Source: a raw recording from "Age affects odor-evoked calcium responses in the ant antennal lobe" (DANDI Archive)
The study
The authors image odour-evoked calcium signals in the antennal lobe of living clonal raider ants (Ooceraea biroi), about two weeks or two months old, to ask whether odour coding differs with age. Ants received five general odorants or two alarm pheromones, at 3% or 48% in paraffin oil, or the oil alone.

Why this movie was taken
It is one of many recordings in that collection, not chosen for what it shows. A 20-day-old worker (young group) received 48% propionic acid, a general odorant, triggered from 2.4 to 7.4 s. GCaMP6s (brighter when calcium rises) is in Orco-positive olfactory sensory axons in the glomeruli. Two-photon, right antennal lobe; up is lateral, right is anterior. Top row: mean of 4 planes 25-70 µm deep; bottom row: mean of 4 planes 85-130 µm deep. Left: fluorescence; right: change from the mean of the first 3 volumes (dark grey none, brighter a rise, black a fall). 40 volumes, 1.21 s apart, 0 to 47.18 s; 0.385 µm per pixel. Only 8 of 33 planes are used, so some glomeruli are missed. Planes were aligned in x and y only: depth shifts can cause flicker or mottling, and bleaching slow dimming. Contrast differs between rows.

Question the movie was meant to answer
Does fluorescence in the antennal lobe change around the odour pulse, and if so where, when and in which direction?

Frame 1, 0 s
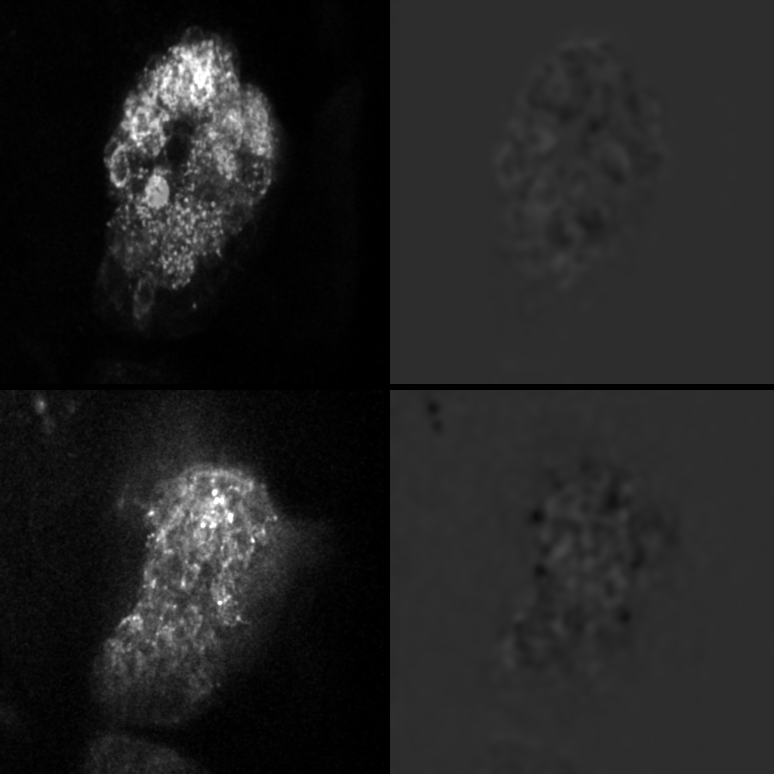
The right antennal lobe is at rest, before odour arrives. It is the ant's first olfactory relay: sensory neurons in the antenna send axons here, and those expressing the same odorant receptor generally converge on one glomerulus, where they synapse onto projection neurons and local interneurons. Clonal raider ants have roughly 500 glomeruli. GCaMP6s sits only in Orco-positive sensory axons, so a rise would report calcium entering their terminals as they fire, the input to the lobe rather than its output.

In the shallow planes these terminals pack into clustered glomeruli, some labelled mainly around their rims and one, toward the medial side, filled compactly; the deeper planes look more fibrous and speckled, probably terminals mixed with incoming axon bundles. Resting brightness reflects sensor amount and axon density as well as calcium, so bright glomeruli are not necessarily active.

The change maps show only fine, mixed rises and falls, with no whole glomerulus standing out; small depth shifts could explain this mottling.

Propionic acid will test which axons respond. In other insects, acids are often detected by ionotropic receptors, which do not need Orco, so this labelled population may see only part of the response, although 48% could also recruit odorant receptors.

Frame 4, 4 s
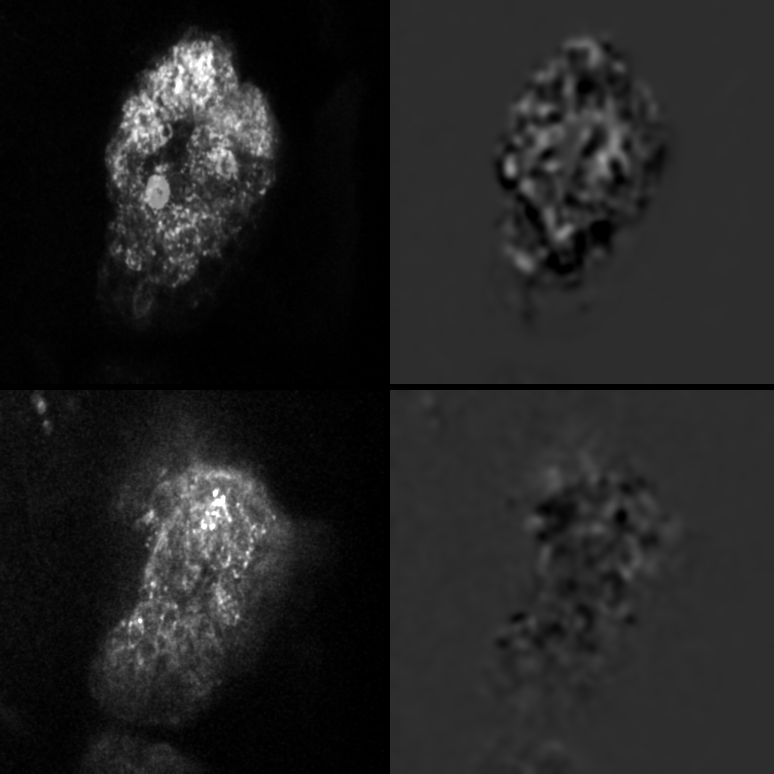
Within about a second of the propionic acid trigger, the antennal lobe has shifted in depth, probably because the ant moved, and this hides whatever calcium response its sensory axons may be making. Rises and falls now lie side by side across both depths, strongest in the shallow planes, whereas little changed up to the trigger (those volumes form the baseline, so they look quiet partly by construction).

The anatomy itself has changed. The rim-labelled glomerulus at the posterior edge loses its open outline, small rings appear elsewhere, and the speckled medial axons rearrange, as expected if the planes now cut different terminals. Calcium entry alone would brighten a glomerulus in place.

A glomerular patch in the anterior-central lobe brightens and could include real axon firing, but dark spots adjoin it. The deep medial falls need not mean inhibition. The odour may have provoked the movement, perhaps through muscles or haemolymph pressure; persistence in one place would favour calcium.

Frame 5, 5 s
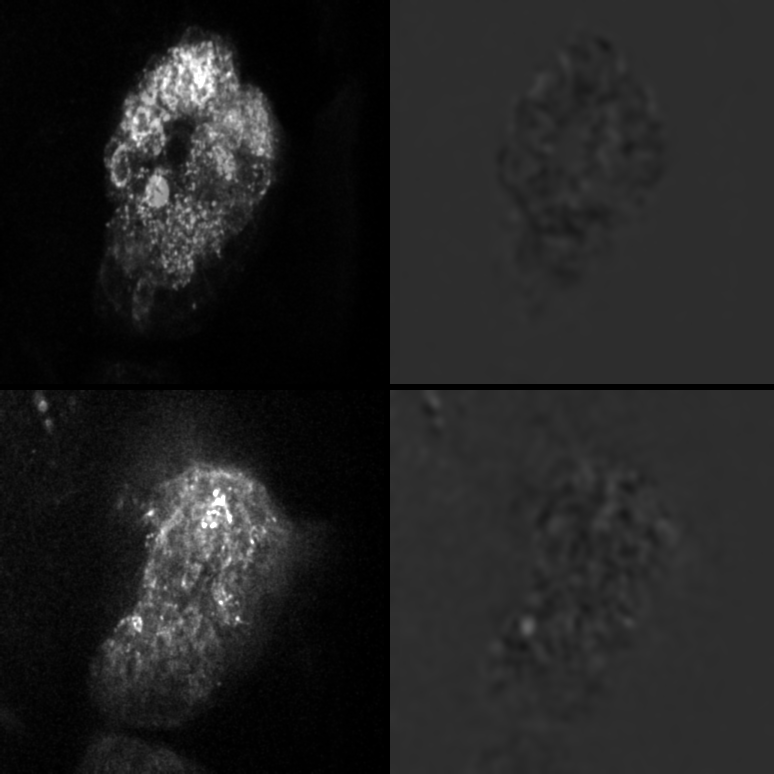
The antennal lobe has settled back to about its resting depth while propionic acid is still being delivered, and one small group of sensory terminals now looks like a candidate calcium response. The open rim of the posterior glomerulus and the speckled medial axons have returned, and the widespread rises and falls have nearly gone.

The anterior-central patch seen at 4 s faded with them, so it was probably mostly movement: GCaMP6s decays slowly, and axons still being driven by odour would not be expected to lose their signal so fast.

What stands out is a compact rise at the posterior edge of the deep planes, matching a small bright structure there, with no equally strong fall beside it. Axons of one receptor type firing into their glomerulus could produce this, but a single volume just after movement cannot settle it. The faint dimming in the shallow medial lobe is more likely residual shift or bleaching than inhibition.

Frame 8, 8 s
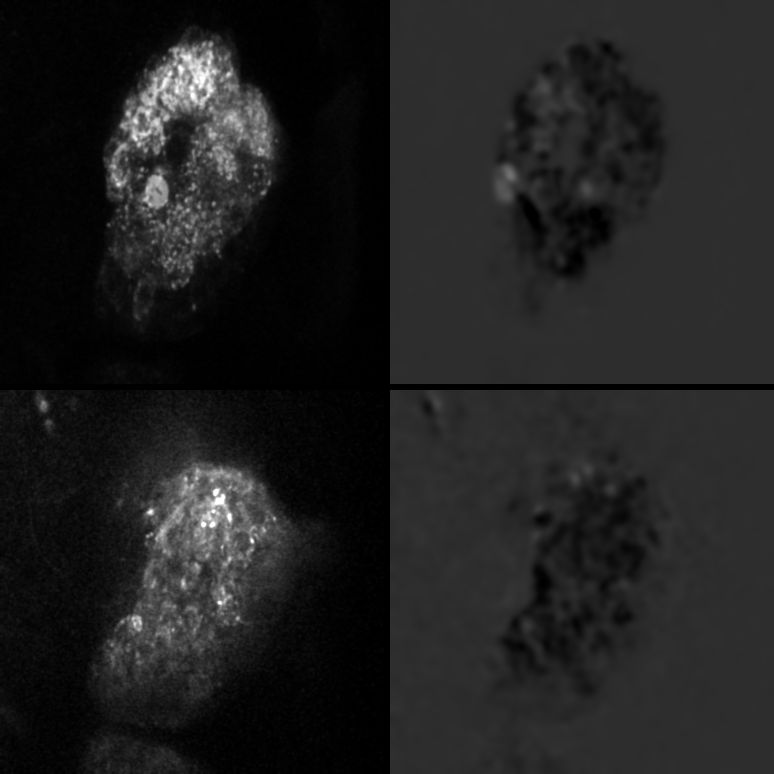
Sensory axons in one posterior patch are now probably taking up calcium in response to propionic acid, while many other terminals begin to dim. The shallow patch, at the medial end of the rim-labelled posterior glomerulus, is about 25% above rest at 6 s and about 40% at 7-8 s, rising while odour is still on and holding as delivery ends. Displacement alone explains it poorly: the 4 s movement made the same patch darker, and its fine structure is now largely kept. A smaller shift does persist, because part of the fine shallow mottling, including the sharp fall beside the compact glomerulus, repeats the pattern of 4 s.

The deep posterior rise noted at 5 s fades by 8 s. It was small, first stood out just after movement and does not recur in a second propionic acid recording from this ant, so it remains weak evidence.

Dimming spreads: the medial speckled axons lose about 10% by 6 s and 18% by 8 s, and the deep terminals about 10%. The 4 s movement left overall brightness unchanged, so movement of that kind does not account for a net fall. Its sudden start argues against bleaching alone. In flies, odours can reduce tonic firing in sensory neurons (PMC5676773), and presynaptic GABA receptors restrain their terminals (PMC4994068); either could contribute here.

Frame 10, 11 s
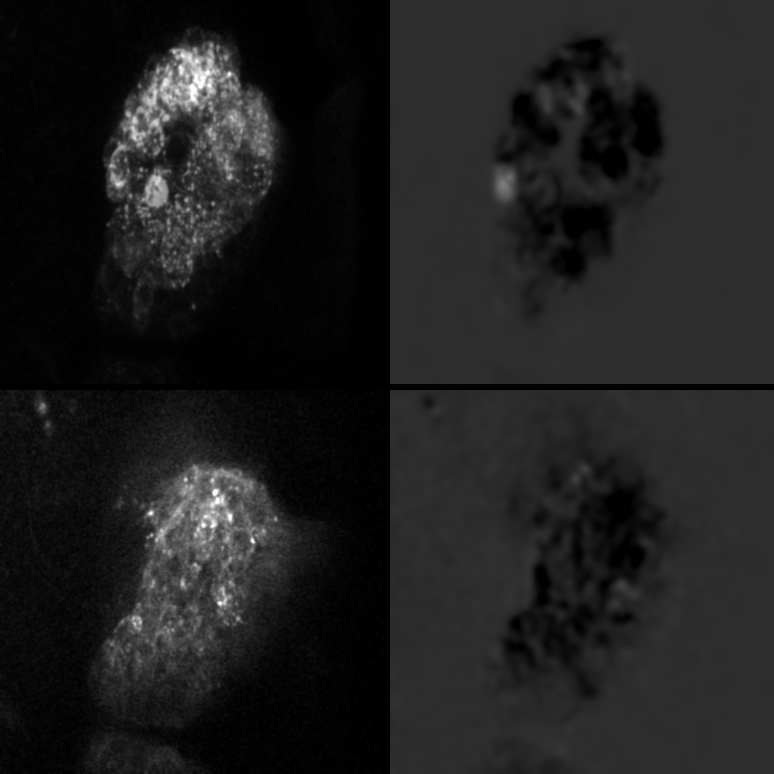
The sensory axons now look as though calcium is falling in many glomeruli while peaking in one. The posterior rise reaches its maximum, nearly 70% above rest, at about 10 s, some 2 s after propionic acid delivery ended, and stays as one compact patch at 11 s. The open rim of the neighbouring glomerulus is clear and the sharp fall beside the patch has faded. That favours calcium entry over displacement, perhaps in a small glomerulus just medial to that rim, with slow GCaMP6s or odour lingering at the antenna delaying the peak. The same patch rises at nearly the same time in a second propionic acid recording from this ant, but not in its recording with an alarm pheromone.

The shallow falls deepen and merge into glomerulus-sized patches along the anterior and lateral lobe and in the medial axons, which have lost about a quarter of their signal, with few matching rises; deep terminals dim most anteriorly. These patches no longer resemble the pattern left by the 4 s movement, and most fine structure is unchanged. Patchiness also argues against bleaching alone. Lower tonic firing in the antenna, or GABA from local interneurons limiting calcium entry at terminals, could explain the falls, but GCaMP6s cannot separate these, and some depth shift may still contribute.

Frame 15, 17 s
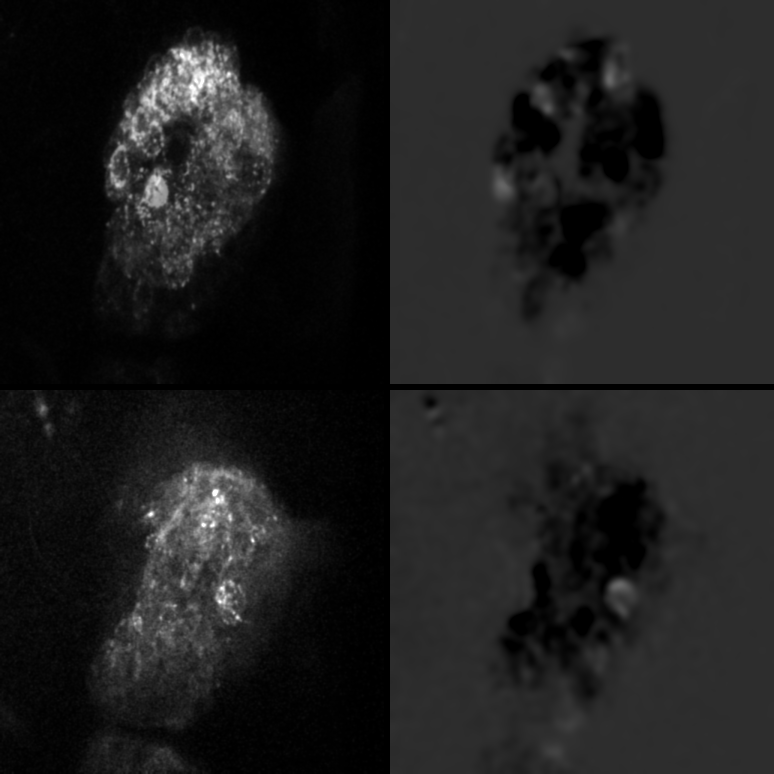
The antennal lobe is passing through a slow, patterned change that probably follows propionic acid, with dimming in most sensory terminals and late brightening in a few. The shallow lobe has lost about 20% of its signal by 17 s and the medial axons about 36%, yet most glomeruli and puncta keep their shapes, unlike at 4 s. The pattern of falls also bears no relation to that movement.

Terminals in a deep glomerulus at the anterior edge, only faintly raised at 11 s, brighten from 12 s into a rounded patch that lasts to 17 s, while its speckled ring becomes clearer. Shallow patches toward the lateral lobe also strengthen. These rises build 4-10 s after delivery ended, late for directly driven axons even with slow GCaMP6s. Lingering odour, or rebound after inhibition, are possible causes. The same two places brighten at the same delay in a second propionic acid recording from this ant, but not in one with an alarm pheromone, which random drift would not predict.

A consistent, odour-provoked displacement remains possible. A ring sharpens at one shallow posterior-lateral glomerulus, and bright spots outside the lobe slide by roughly 1 µm relative to it.

The posterior rise weakens to about 45% but stays in place, as slowly decaying calcium would.

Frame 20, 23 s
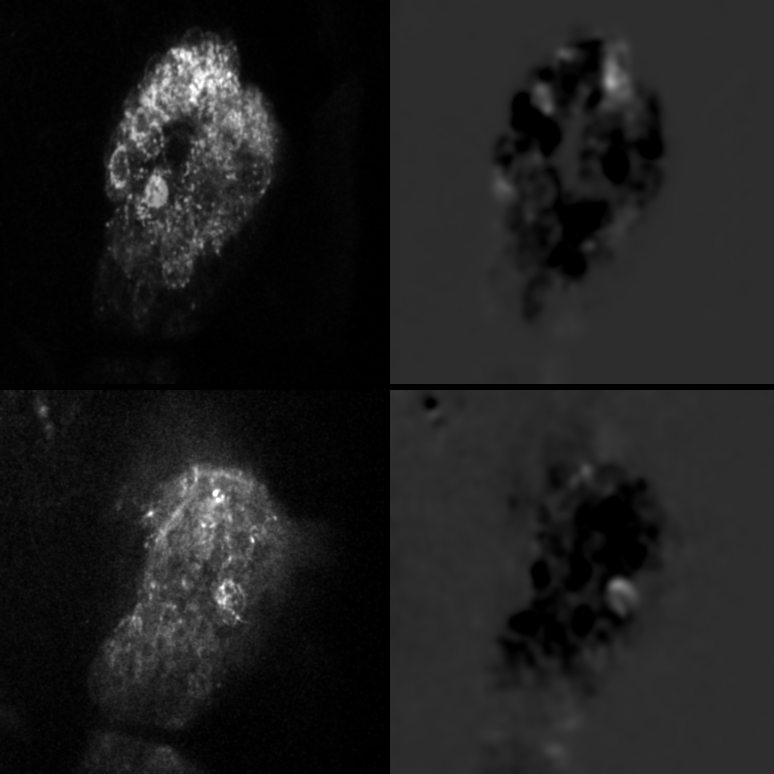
The antennal lobe is still far from its resting pattern 16 s after propionic acid ended, and its glomeruli now diverge, some recovering, some still dimming and some brightening past rest. The late rise in the lateral-anterior shallow lobe strengthens from about 17% to 34%, while the fall next to it shrinks from its lateral side. The medial axons reach their lowest level, nearly 40% below rest, and the posterior-lateral fall stays at about 35%, so recovery is not lobe-wide.

In the deep planes, the anterior glomerulus holds its rise, now more crescent-shaped, near its maximum. Deep falls spread through the central lobe and bright puncta dim, to which bleaching may add.

The lobe has not jumped between volumes, and the pattern does not match its earlier fast movement. A second propionic acid recording from this ant shows much the same shallow map at this time, so an effect of the odour is more likely than chance drift. Such a slow course would need prolonged changes in firing, lingering odour or rebound from inhibition. Acid reaching the axons, which could dim the sensor directly, or a repeatable displacement of the brain are further possibilities.

The posterior rise weakens to about 20-30% but stays in place, as fading calcium would.

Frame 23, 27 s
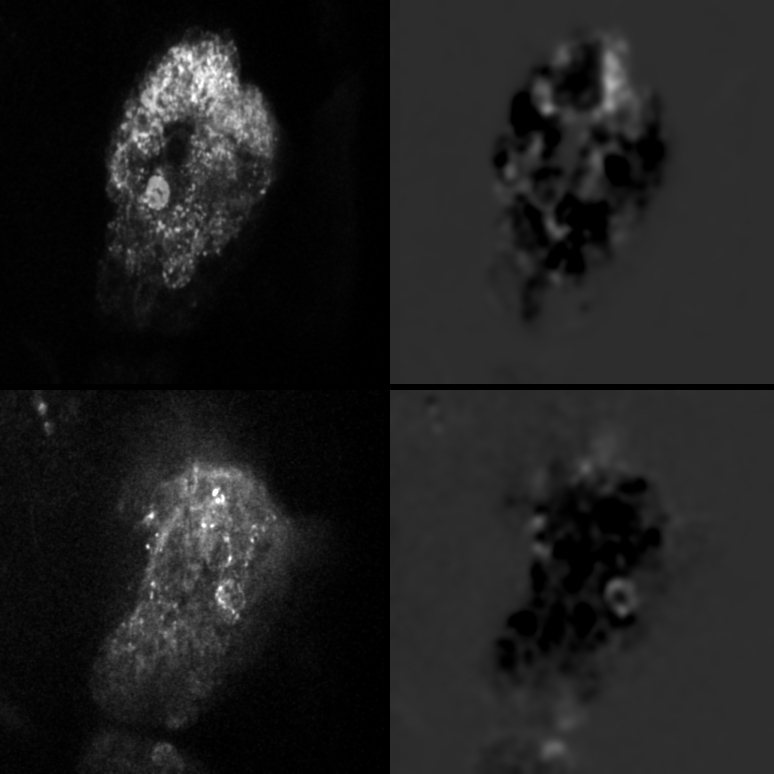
The antennal lobe holds almost steady until 25 s, then moves abruptly in depth between 25 and 27 s, about 20 s after propionic acid ended. Glomeruli change form within one volume. The open posterior rim collapses as it did at 4 s, new bright puncta line up in the deep planes, and a bright spot appears in the tissue medial to the lobe. The sudden change repeats much of the 4 s pattern, as movement along the same path would. Calcium entry would not redraw so many terminals at once, whereas a movement, perhaps muscle contraction or a haemolymph pressure change, would. Because it happens without odour, my suggestion that odour provoked the 4 s movement is weakened.

The deep anterior glomerulus turns from a crescent-shaped rise into a ring with a dark centre, as expected if the planes now cut its terminal-rich rim differently.

The posterior rise had faded to about 10% by 25 s, before the jump, which fits decaying calcium. The small spot now there adjoins a fall, so it is no renewed response. The lateral-anterior rise passes through the jump and reaches nearly 50%. It builds over the same period in a second propionic acid recording from this ant, so it is probably a slow consequence of the odour rather than part of this movement.

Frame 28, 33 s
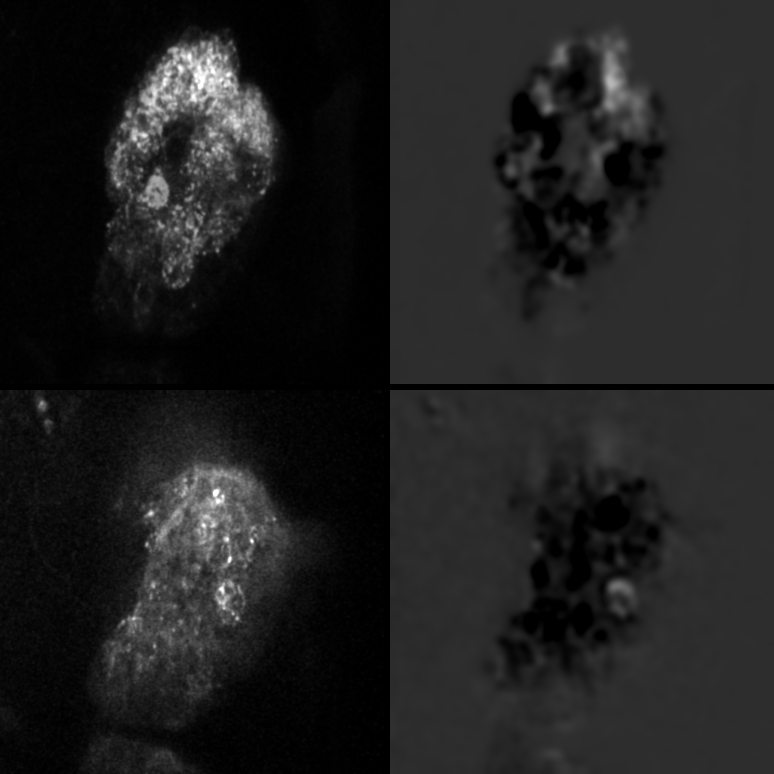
The antennal lobe stays displaced after the 27 s movement and begins to swing, while the slow change that followed propionic acid continues underneath. At 31 s the fine structure of the shallow glomeruli departs further from rest than at 27 s, and it partly returns at 33 s. In the deep planes, the bright spot in the tissue medial to the lobe is lost by about 29 s, although it flickers back weakly. Shifting planes explain these abrupt changes.

The shallow falls recover more smoothly. The medial axons climb from about 27% to 19% below rest, an anterior-lateral patch returns to its resting level, and the neighbouring lateral-anterior rise holds near 50% and spreads. This course runs through the swings and resembles that in a second propionic acid recording from this ant, so returning firing or release from inhibition is plausible. Bleaching is not reversed this way, so it contributes little to those shallow falls. The deep lobe barely recovers, and there it may contribute.

The deep anterior glomerulus keeps its rise, while its dark centre partly fills at 29 s, reopens and fills again by 33 s, suggesting small depth shifts rather than bursts of firing. At the posterior edge, the small rise flickers beside its fall, so it does not revive the earlier response.

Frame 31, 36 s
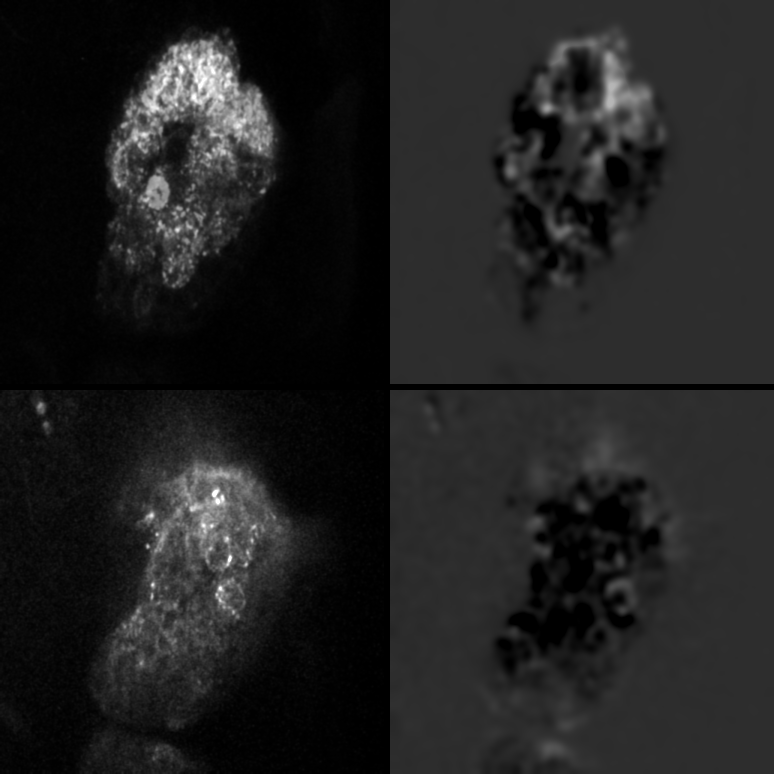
The antennal lobe is rocking back and forth in depth nearly 30 s after propionic acid ended, and this fast movement rides on slow changes that persist in its sensory axons. The same pattern comes and goes. At 34 s, and again more strongly at 36 s, a V-shaped rise appears among the shallow medial axons, the deep falls strengthen and tissue medial to the lobe brightens; at 35 s the lobe looks much as it did at 33 s. GCaMP6s decays too slowly for firing to switch so many terminals on and off between volumes.

At 36 s the deep anterior glomerulus opens from a filled patch into a weaker crescent, while a second ring of terminals sharpens beside it, as expected if the planes cut both at a new level. Muscle contractions or haemolymph pulses probably drive this, though one volume every 1.2 s cannot give their true rhythm.

The lateral-anterior rise behaves differently. It stays about 50% above rest at both positions, and the anterior-lateral patch beside it, which had dimmed after the odour, is now slightly above rest. These slow shifts are therefore not products of the rocking.

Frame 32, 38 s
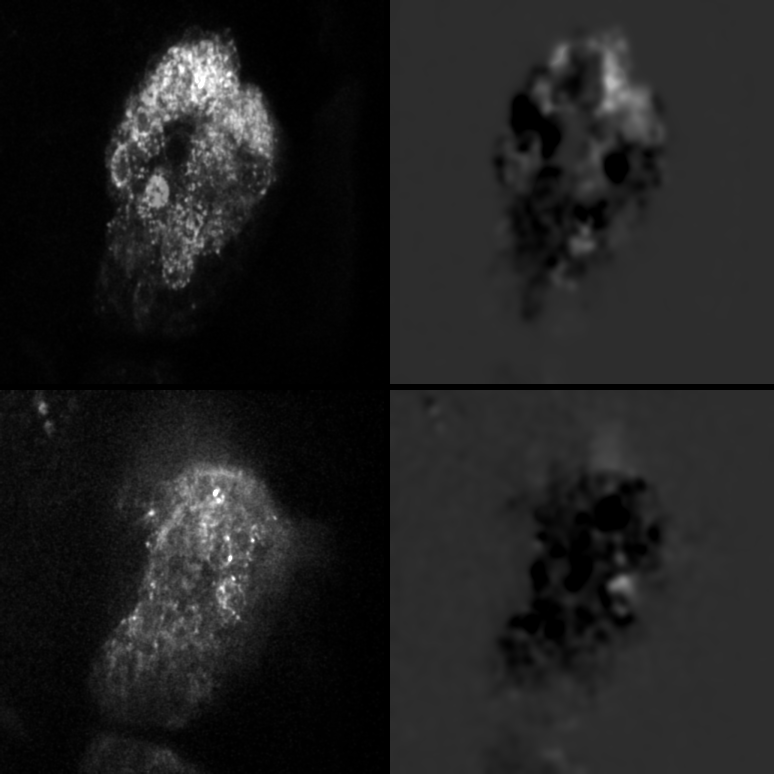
The antennal lobe swings back within one volume, so its sensory axons are again displaced rather than switching calcium on and off. In the shallow planes the V-shaped medial rise shrinks to a small patch, the surrounding falls soften, and the posterior glomerulus regains its open rim. In the deep planes the second ring of terminals disappears while the anterior glomerulus refills into a compact bright patch, and the tissue medial to the lobe dims. This reverses most of what appeared at 36 s, as another swing of the rocking would.

Some changes survive both positions: the lateral-anterior shallow rise, still about 50% above rest, the rounded anterior fall, the elongated posterior-lateral fall and much of the deep dimming. The rocking alone cannot explain these. The lateral-anterior and posterior-lateral changes also occur in a second propionic acid recording from this ant, so they are more likely slow after-effects of the odour, or of a displacement it provokes repeatably, than a chance offset in depth. Bleaching could add to the deep dimming, which has hardly recovered in the 30 s since the pulse.

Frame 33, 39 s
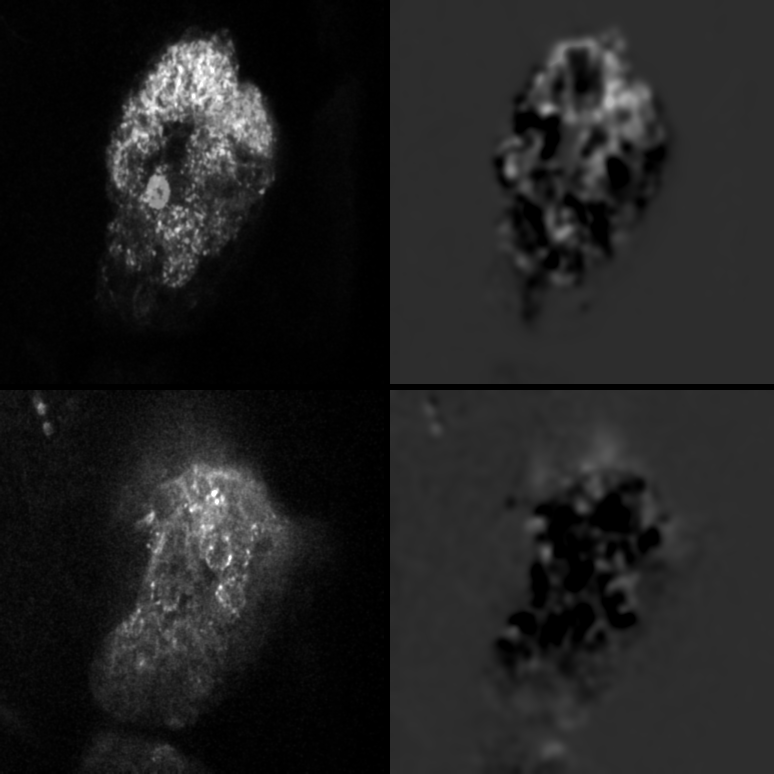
The antennal lobe swings away again within one volume, further than at any earlier moment, and its sensory axons show displacement rather than a new calcium response. In the shallow planes the posterior glomerulus loses its open rim and leaves a curved rise beside falls, the compact glomerulus is cut to a smaller profile, and the medial axons split into rises flanked by deeper falls. In the deep planes the second ring of terminals returns, and spots outside the lobe, on its posterior-lateral side, sharpen along with the tissue medial to it. Firing in Orco-positive axons would not bring structures beyond the lobe into view.

The deep anterior glomerulus loses nearly all of the rise it had kept since about 12 s, as falls merge around it. So fast a loss is movement, not calcium decay; it shows that the planes now miss much of this glomerulus, but does not reveal what first brightened it.

The lateral-anterior shallow rise becomes more broken and partly rings a dark core, yet it still averages about 44% above rest. Even the largest swing therefore changes it only slightly, which argues that it is not mainly a depth effect.

